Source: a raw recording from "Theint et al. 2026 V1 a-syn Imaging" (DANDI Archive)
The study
Thy1-jRGECO1a mice were injected in primary visual cortex (V1) with alpha-synuclein pre-formed fibrils, which seed aggregates like those of Lewy body dementias, or a control solution. They were imaged awake through a cranial window over the following months, to ask how the pathology affects spontaneous and visually evoked activity.

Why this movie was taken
It is one of many recordings, not chosen for what it shows. Mouse 627, awake and head-fixed, 4 months after injection; the file does not say which injection it got. Two-photon imaging, upper layers of V1, depth not given. jRGECO1a brightens when neurons and their processes fire; this channel does not report aggregates. Left: fluorescence, fixed contrast. Right: same field, rise above each pixel's 30th percentile in the clip (dF/F), black 0% to white +61%; faint flickering grain is photon noise. By protocol, gratings drifting in one of 8 directions appeared to the opposite eye for 1 s, with 3 s of gray between; onsets and directions are not in the file. Recorded at 10 Hz, 4 raw frames averaged, so 0.4 s per frame: 150 frames, 0 to 59.6 s, an excerpt (raw frames 295-894 of 1500). Pixels 1.1 µm. Frames are aligned in plane and smoothed; motion in depth and bleaching are not corrected. The picture may be rotated or mirrored.

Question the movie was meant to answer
Which cells and processes, if any, change in brightness while gratings are shown, and when?

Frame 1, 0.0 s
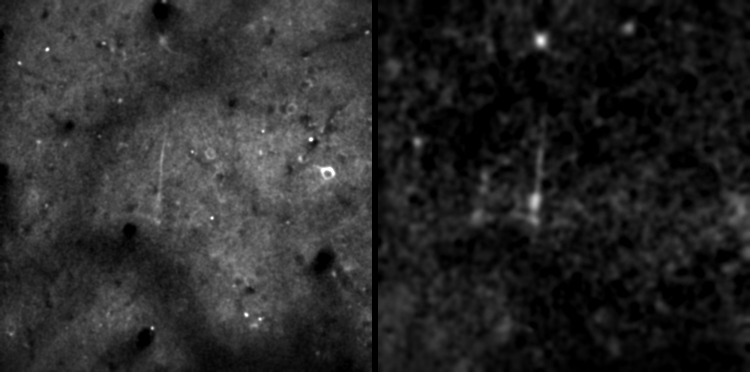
This is the upper cortex of V1 in an awake mouse, mostly a dense felt of dendrites and axons, with few cell bodies in the plane. In Thy1 lines the indicator is expressed mainly in excitatory pyramidal neurons. When a neuron spikes or its dendrites depolarise strongly, calcium enters through voltage-gated channels and binds jRGECO1a, which brightens quickly and fades within a few tenths of a second; in other Thy1-jRGECO1a lines, V1 cells had half-decay times of only 0.11-0.18 s after a grating response [PMC6181368]. One 0.4 s frame is therefore long enough for most of a signal to be lost once firing stops. Many mouse V1 neurons prefer particular drifting directions, so each grating should recruit a subset; the experiment asks whether seeded synuclein pathology alters that recruitment. Neither the injection nor the grating times are known here.

At the start most of the tissue is near baseline, but one neurite is already active: a thin, straight process about 100 µm long is raised in dF/F, most strongly at a swelling near its branched end, so calcium is elevated along a connected stretch. It is probably a pyramidal dendrite, though an axon cannot be excluded. A separate compact spot near a vessel is also high, perhaps a process crossing the plane. The brightest ring-shaped cell, with a dark nucleus, shows no matching rise; its brightness reflects high expression or steadily high calcium. Round dark gaps are probably vessels, and the broad dark bands probably shadows of surface vessels.

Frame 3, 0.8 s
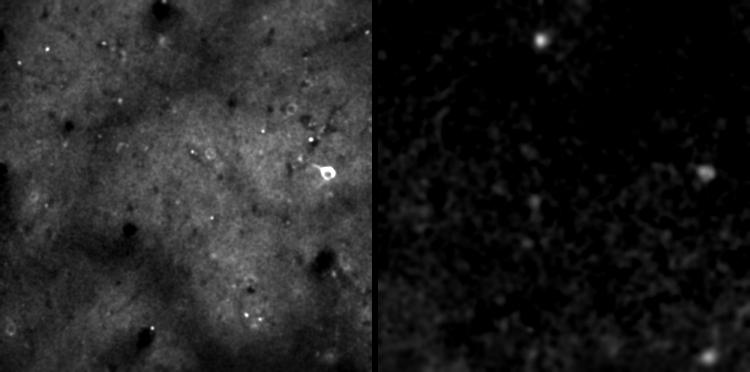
Activity passes from one set of processes to another within a second. The long neurite falls back toward baseline: its shaft is fainter by 0.4 s and gone by 0.8 s, leaving a weak rise at the swelling. This fits a brief burst ending, with calcium being pumped out and the indicator unbinding. The brightest ring-shaped neuron rises in dF/F at 0.4 s and stays raised at 0.8 s, while a short process joined to its soma becomes visible, so it has probably just fired. Its calcium is therefore not simply steady, as the first note allowed.

The spot near the vessel peaks at 0.4 s, with faint thin branches beside it, then declines, which supports an active process crossing the plane. Another compact spot is active near the field's edge at 0.8 s.

Much of the surrounding neuropil also dims at 0.8 s. Shared input may have dropped, but a small depth shift could dim it, hide the neurite and reveal the soma's process. Without grating times, none of this can be called visually evoked.

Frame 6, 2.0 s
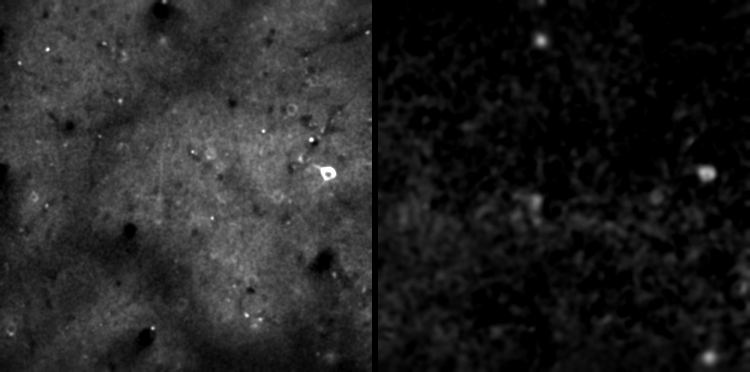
The long neurite fires again. Its swelling, side branch and shaft brighten together at 1.6 s, having been at baseline at 1.2 s, and by 2.0 s mostly the swelling remains. A connected stretch rising within one 0.4 s sample fits regenerative spiking spreading through a dendrite, with the thin shaft clearing calcium faster than the swelling. The surrounding neuropil rises from 1.2 s and dims with it, so shared input may have driven both.

A small round soma to its side also brightens at 1.6 s and stays raised. The brightest neuron remains high throughout, suggesting repeated firing rather than one brief burst. The compact process near the field's edge peaks at 1.2 s, with a faint strand attached, and the one near the vessel persists.

Some faint cell rings change from blurred to sharp, or the reverse, so a shift in depth may exaggerate the neurite's appearance and rapid loss. One recurrence does not show grating locking.

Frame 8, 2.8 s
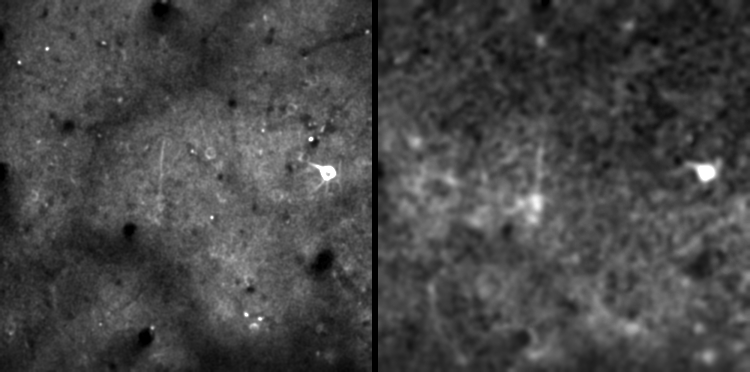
V1 enters a strong, shared burst of activity. The felt of dendrites and axons lifts slightly at 2.4 s, then brightens across the whole field at 2.8 s, most around the long neurite and less toward the far vessel. In the same sample the brightest neuron reaches the top of the dF/F scale with its proximal process and fine dendrites, and the long neurite's shaft, swelling and side branch return with a separate curved process. So many elements rising together within 0.4 s fits shared synaptic input driving both neuropil and spiking; it could be visual or arousal-related.

The tissue also moves a little. The image jumps slightly within the plane during these seconds, and the fine background texture changes between 2.4 and 2.8 s, so a small depth shift probably accompanies the burst and may exaggerate some elements. It does not by itself explain the brightest neuron's rise: its dark nucleus partly fills in because strongly lit cytoplasm spills into it, which needs no change of plane. The small round soma, which peaked at 2.4 s, sinks into the raised neuropil at 2.8 s. With an indicator this fast, that could simply be firing that has ended. The long neurite's return may owe something to both calcium and movement.

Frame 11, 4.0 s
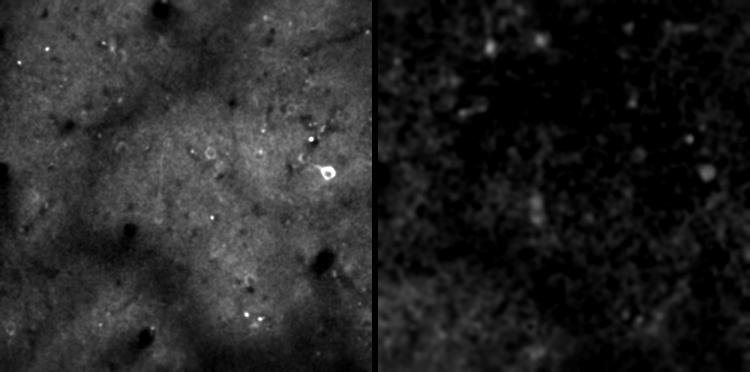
The shared activity episode ends, and population calcium falls back toward baseline. The neuropil is already lower by 3.2 s, drops clearly at 3.6 s and is near the floor almost everywhere at 4.0 s. This fall takes over a second, slower than the indicator itself fades, so the input probably weakened gradually rather than stopping at once. The episode lasted roughly as long as a grating would, but that does not show it was visually evoked.

The long neurite fades in parallel, its shaft first, leaving a weak rise at the swelling, as after its previous event. A compact process beside the large vessel flares only at 3.2 s, so a brief local event is likely, though a passing change of plane is possible.

The brightest neuron stays high through 3.6 s, then loses about two-thirds of its signal by 4.0 s as its finer dendrites dim and its dark nucleus reopens. Such a drop within one sample is within reach of fast calcium clearance and indicator unbinding once firing stops. The background texture has not returned to its earlier pattern, so the small shift that accompanied the burst probably persists, and the plane moving back is not the likely reason for the neuron's fall.

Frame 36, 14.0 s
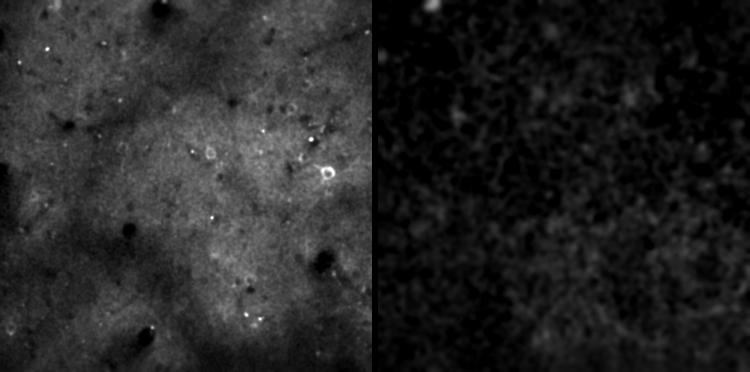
V1 passes through two more shared bursts and then returns to quiet. The neuropil jumps from its floor at 6.0 s to a peak at 6.8 s, when the brightest neuron with its process, a compact structure just beside it, the process by the large vessel and two mid-field structures flare together. It rises again over 10.0-11.2 s, peaking near 10.8 s, when a small round soma fires far from the brightest neuron, and drops to its floor by 11.6 s. With the burst at 2.8 s, three peaks now lie 4 s apart, the length of one grating cycle. That is suggestive of visual drive, but activity also rises between them, at 8.0-8.8 s.

The brightest neuron is highly active well beyond the broad bursts: it is strongly raised at 4.8-5.2 s over quiet neuropil, again at 6.4-8.4 s, and with its process at 10.4 s. Its own spiking therefore probably contributes. By 14.0 s it is near baseline.

The long neurite rises at 8.0-8.4 s and again at 12.0-12.8 s, brightest at its swelling, each time with the spot near the vessel. Both events come more than a second after a broad peak, and at the second the neuropil is low, so this neurite does not simply follow its surroundings. A late or separate input could explain it; a small tissue movement may add to it. A compact structure at the field's edge is bright at 13.6 s and fading at 14.0 s.

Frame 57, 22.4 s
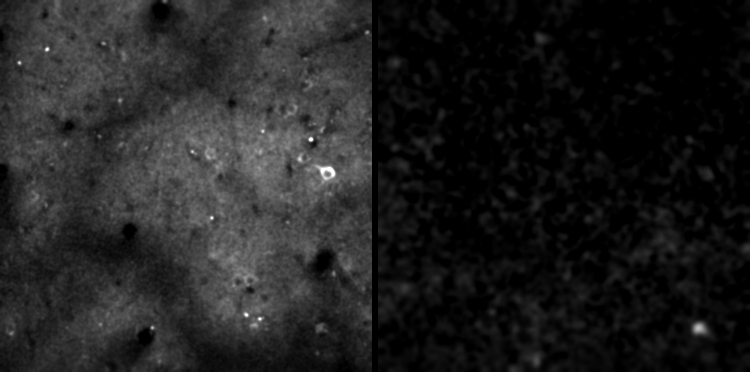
V1 is quiet again at 22.4 s after further rises. The neuropil peaks at 14.8 s, when a triangular soma in mid-field lights up together with a process leaving it, and rises more weakly around 18.4-19.2 s, when a compact cell far from it peaks. These continue the 4 s spacing of the peaks at 2.8, 6.8 and 10.8 s, though separate rises at 17.2-17.6 and 20.8 s do not belong to that series. Grating-locked input on top of ongoing activity would produce such a mixture.

The brightest neuron is raised for much of 18.4-21.6 s, with peaks at 18.4, 20.0 and 21.2 s. At 20.0 s its soma and proximal process stand out while the neuropil sits at its floor, so its signal is not bleed-through from surrounding fibres and probably reflects its own spiking. At 19.2 s its signal is at a low point just as the structure beside it and another mid-field spot flare. Bright static spots nearby do not change with this exchange, so it is more likely different elements taking turns to fire than a change of plane.

A small soma near the field's edge rises faintly at 22.0 s and clearly at 22.4 s while its surroundings stay quiet. It has probably just fired: a cell that is dim at rest appears in fluorescence when its calcium rises, so a newly visible outline does not require it to have entered the plane.

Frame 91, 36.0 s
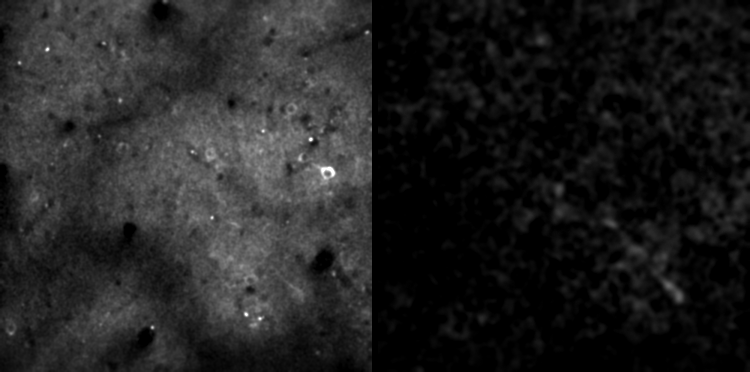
V1 passes through four broad rises, at 22.8, 26.8-27.2, 30.4-30.8 and 34.8-35.2 s, and returns to quiet. They continue the 4 s series that began at 2.8 s, which makes grating-locked drive the best explanation so far; extra rises, for example at 24.8 and 28.4-29.2 s, show ongoing activity between them.

Different cells join each time, as expected if each grating direction recruits its own subset. The structure beside the brightest neuron flares strongly at 24.8-25.2 s, leading the neuron, which joins at 25.2 s. At 26.8-27.2 s the triangular mid-field soma gives its strongest response so far, with its process, and the brightest neuron is high too. Small somata rise one after another between bursts, one in the cluster above the brightest neuron at 34.0 s and another far from it at 34.4 s, when the neuropil is at its floor. At 35.2 s the brightest neuron, its process and the structure beside it flare together above a broad neuropil rise.

The soma then loses about 70% of its signal by 35.6 s, which a fast indicator and rapid calcium clearance can account for without movement. The edge soma, after flaring at 22.4 s, fires again in the same place at 24.8 s, so it is a neuron that is dim at rest rather than one drifting through the plane. By 36.0 s a long oblique process is weakly raised, while the brightest neuron is near baseline.

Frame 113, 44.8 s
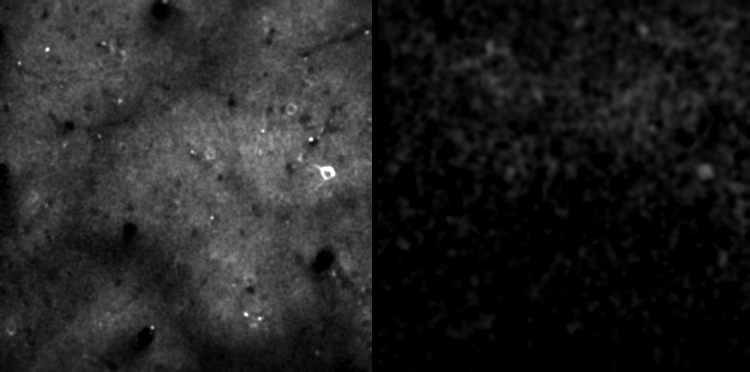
V1 passes through two more widespread rises, at 38.8 and 42.8 s, again 4 s apart and in step with the series since 2.8 s, with separate smaller events between them. At 38.8 s the triangular mid-field soma fires with its process, together with a soma in the cluster above the brightest neuron, while that neuron is only moderately raised. The edge soma follows at 39.2 s in the same place as before. The triangular soma thus fires at some of the 4 s rises and is weak at others, which would fit a neuron tuned to certain directions.

The brightest neuron fires alone at 40.4 s and is still raised at 40.8 s, with the neuropil at its floor, so its own spiking rather than shared input probably drives this event.

The neuropil lifts at 42.4 s and peaks at 42.8 s, when the long neurite returns with its swelling and fainter, roughly parallel processes beside it. Its position and shape match its earlier events, so this is probably the same process active again with its surroundings. The mid-field triangular soma and a soma in the cluster stand out at 43.2 s as the neuropil falls.

A compact structure far from them glows at 44.0-44.4 s over silent neuropil and fades by 44.8 s, consistent with a local calcium event independent of shared input. At 44.8 s the neuropil is raised weakly on one side only, and the brightest neuron is faintly raised.

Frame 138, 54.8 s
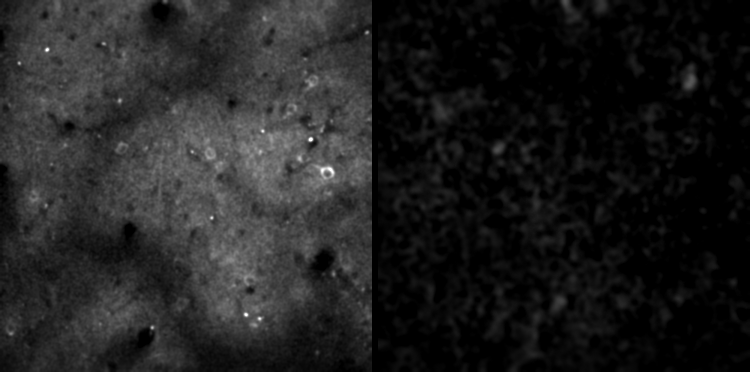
V1 shows three further broad rises, at 46.8, 50.4-50.8 and 54.4 s, spaced close to 4 s and in step with the earlier series, with quiet stretches between them. This regularity over so many cycles makes it hard to explain them all as spontaneous activity; drive by the gratings is the likeliest cause.

Individual cells again differ. The brightest neuron fires at 48.0 s over silent neuropil. The structure beside it flares at 50.0 s before the neuron rises; at 50.4 s the neuron, a cluster soma and the small round soma last seen strongly active at 2.4 s fire together, within neuropil that is raised mainly around them.

By 51.2 s the brightest neuron has fallen, and the long neurite stands out with its swelling, strongest at 51.2-51.6 s. The swelling outlasts most of the shaft at 52.0 s, with the neuropil near its floor, and is gone by 52.4 s. Slower calcium clearance in the thicker compartment fits. Fine background structure also shifts at 51-52 s, so a little tissue movement may add to the neurite's rise.

During the quiet, a compact structure flares at 52.8 s and another at the field's edge stays raised to 53.6 s, suggesting local calcium events. The neuropil is falling again by 54.8 s, when two small somata rise. Static spots do not change then, so they have more likely fired than entered the plane.

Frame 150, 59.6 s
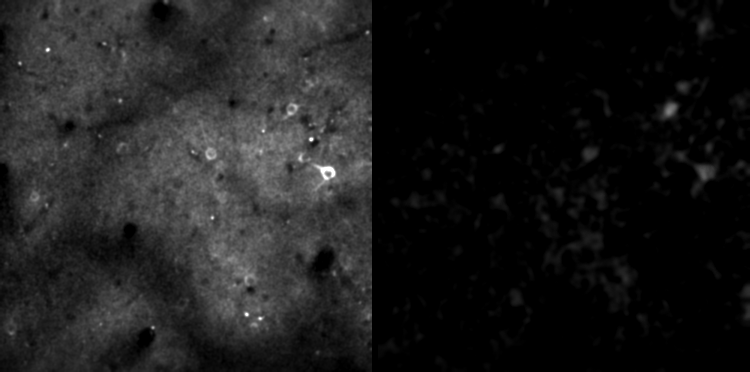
V1 ends the clip with one more broad rise, strong at 58.8 s and nearly over by 59.6 s, again 4 s or slightly more after the last and in step with the series since 2.8 s. A weaker rise at 56.4-57.6 s falls between cycles, so ongoing activity is laid over the rhythm rather than replacing it. The neuropil is otherwise at its floor at 55.6-56.0 s and low at 58.0-58.4 s.

During the 58.8 s rise the triangular mid-field soma fires, as it did at 14.8-15.2, 26.8-27.2 and 38.8 s, and is fading by 59.6 s. Its return in the same place and shape marks it as a cell that is dim at rest and lights up when it fires.

The weaker rise recruits other elements: a cluster soma peaks at 57.2 s, and the structure beside the brightest neuron, a mid-field spot and the structure at the field's edge flare at 57.6 s. The brightest neuron stays low throughout, so it and the structure beside it need not share firing.

At 59.6 s the brightest neuron, with its process, a second cluster soma and another mid-field soma rise above quiet neuropil, so spiking is plausible. The cluster soma raised at 57.2 s has dimmed to its resting outline, as expected once its calcium is cleared.

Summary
V1's excitatory neurons report firing through jRGECO1a: spikes and strong dendritic depolarisation admit calcium, the indicator brightens, and in related Thy1 lines its signal halves within 0.2 s once firing stops [PMC6181368]. Over this minute the population brightened in a regular series of short, broad neuropil rises at about 2.8, 6.8, 10.8, 14.8, 18.8, 22.8, 26.8, 30.8, 35, 38.8, 42.8, 46.8, 50.6, 54.4 and 58.8 s, strongest at the start and barely visible near 18.8 s. Smaller rises came between them. Different cells joined each time. A triangular mid-field soma fired with only some rises (clearest at 14.8-15.2, 26.8-27.2, 38.8 and 58.8 s). The brightest neuron was raised repeatedly until about 10.4 s, near baseline from about 13.5 to 18 s, raised intermittently until 50.8 s, then low until 59.6 s. Its events at 4.8-5.2, 20.0, 40.4 and 48.0 s came over quiet neuropil, so its own spiking probably contributed. A long, straight neurite, probably a dendrite, was active at 0.0, 1.6, 2.8, 8.0, 12.4, 42.8 and 51.6 s. The tissue moved slightly, most clearly in the first 5 s, but most cells that appeared and vanished did so in the same place, beside unchanging static spots, as cells that are dim at rest would do when they fire.

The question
Largely yes for the population, partly for single cells. The neuropil brightens in step with a 4 s cycle, the length of one grating plus gray. In all 15 cycles it is above that cycle's average at the same moment, and of the periods tried from 2.8 to 6 s, 4.0 s explains by far the most variation (37%; no other more than 20%); chance alignment would give this less than once in 5,000 trials. The rise lasts about 1 s, like a grating, and averages about 7% in fluorescence. A black-screen recording from the same mouse a month later shows no significant 4 s rhythm, while another grating recording from this mouse and one from a second mouse do; recordings from two other mice do not show it clearly. Visual drive is therefore the most likely cause. The triangular soma and several small somata share the rhythm; the brightest neuron only tends to. Static spots change by a few percent on average over the cycle and in-plane shifts do not follow it, so movement is unlikely to explain it, although arousal at each grating could contribute. Exact onsets and directions are unknown, so latency and tuning cannot be measured. With the injection unknown, nothing here can be attributed to synuclein pathology.

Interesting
Which cells respond may repeat every eight cycles (32 s), as it would if eight directions were shown in a fixed order: the triangular soma fires at both 6.8 and 38.8 s, and at both 26.8 and 58.8 s. Confidence is low to moderate, because there are only seven such pairs and the order is not known. The stimulus log, or a longer recording, would test it.

Not every element follows the neuropil's timing. The long neurite and the spot near the vessel rise together more than a second after the broad peaks (about 8.0-8.4, 12.4 and 51.6-52.0 s). They may carry a late or offset response, or a small movement after each grating may bring them into view. Confidence is low. A static structural marker imaged at the same time would separate these.

The structure beside the brightest neuron sometimes brightens with it (6.8, 22.8, 25.2 and 35.2 s) and sometimes without or before it (19.2, 24.8, 50.0 and 57.6 s). It probably belongs to another cell that shares some input. I am fairly sure the timing differs, but unsure of its identity; a volume stack would show it.

Small bright puncta persist in fluorescence throughout, mostly without matching dF/F. jRGECO1a is known to accumulate in lysosomes [PMC4846379, PMC6181368], and lipofuscin autofluoresces, so either is plausible; they should not be read as synuclein aggregates. I am confident that they persist, but not of their origin. Emission spectra, LAMP1 and phospho-synuclein staining, and control mice would test this.

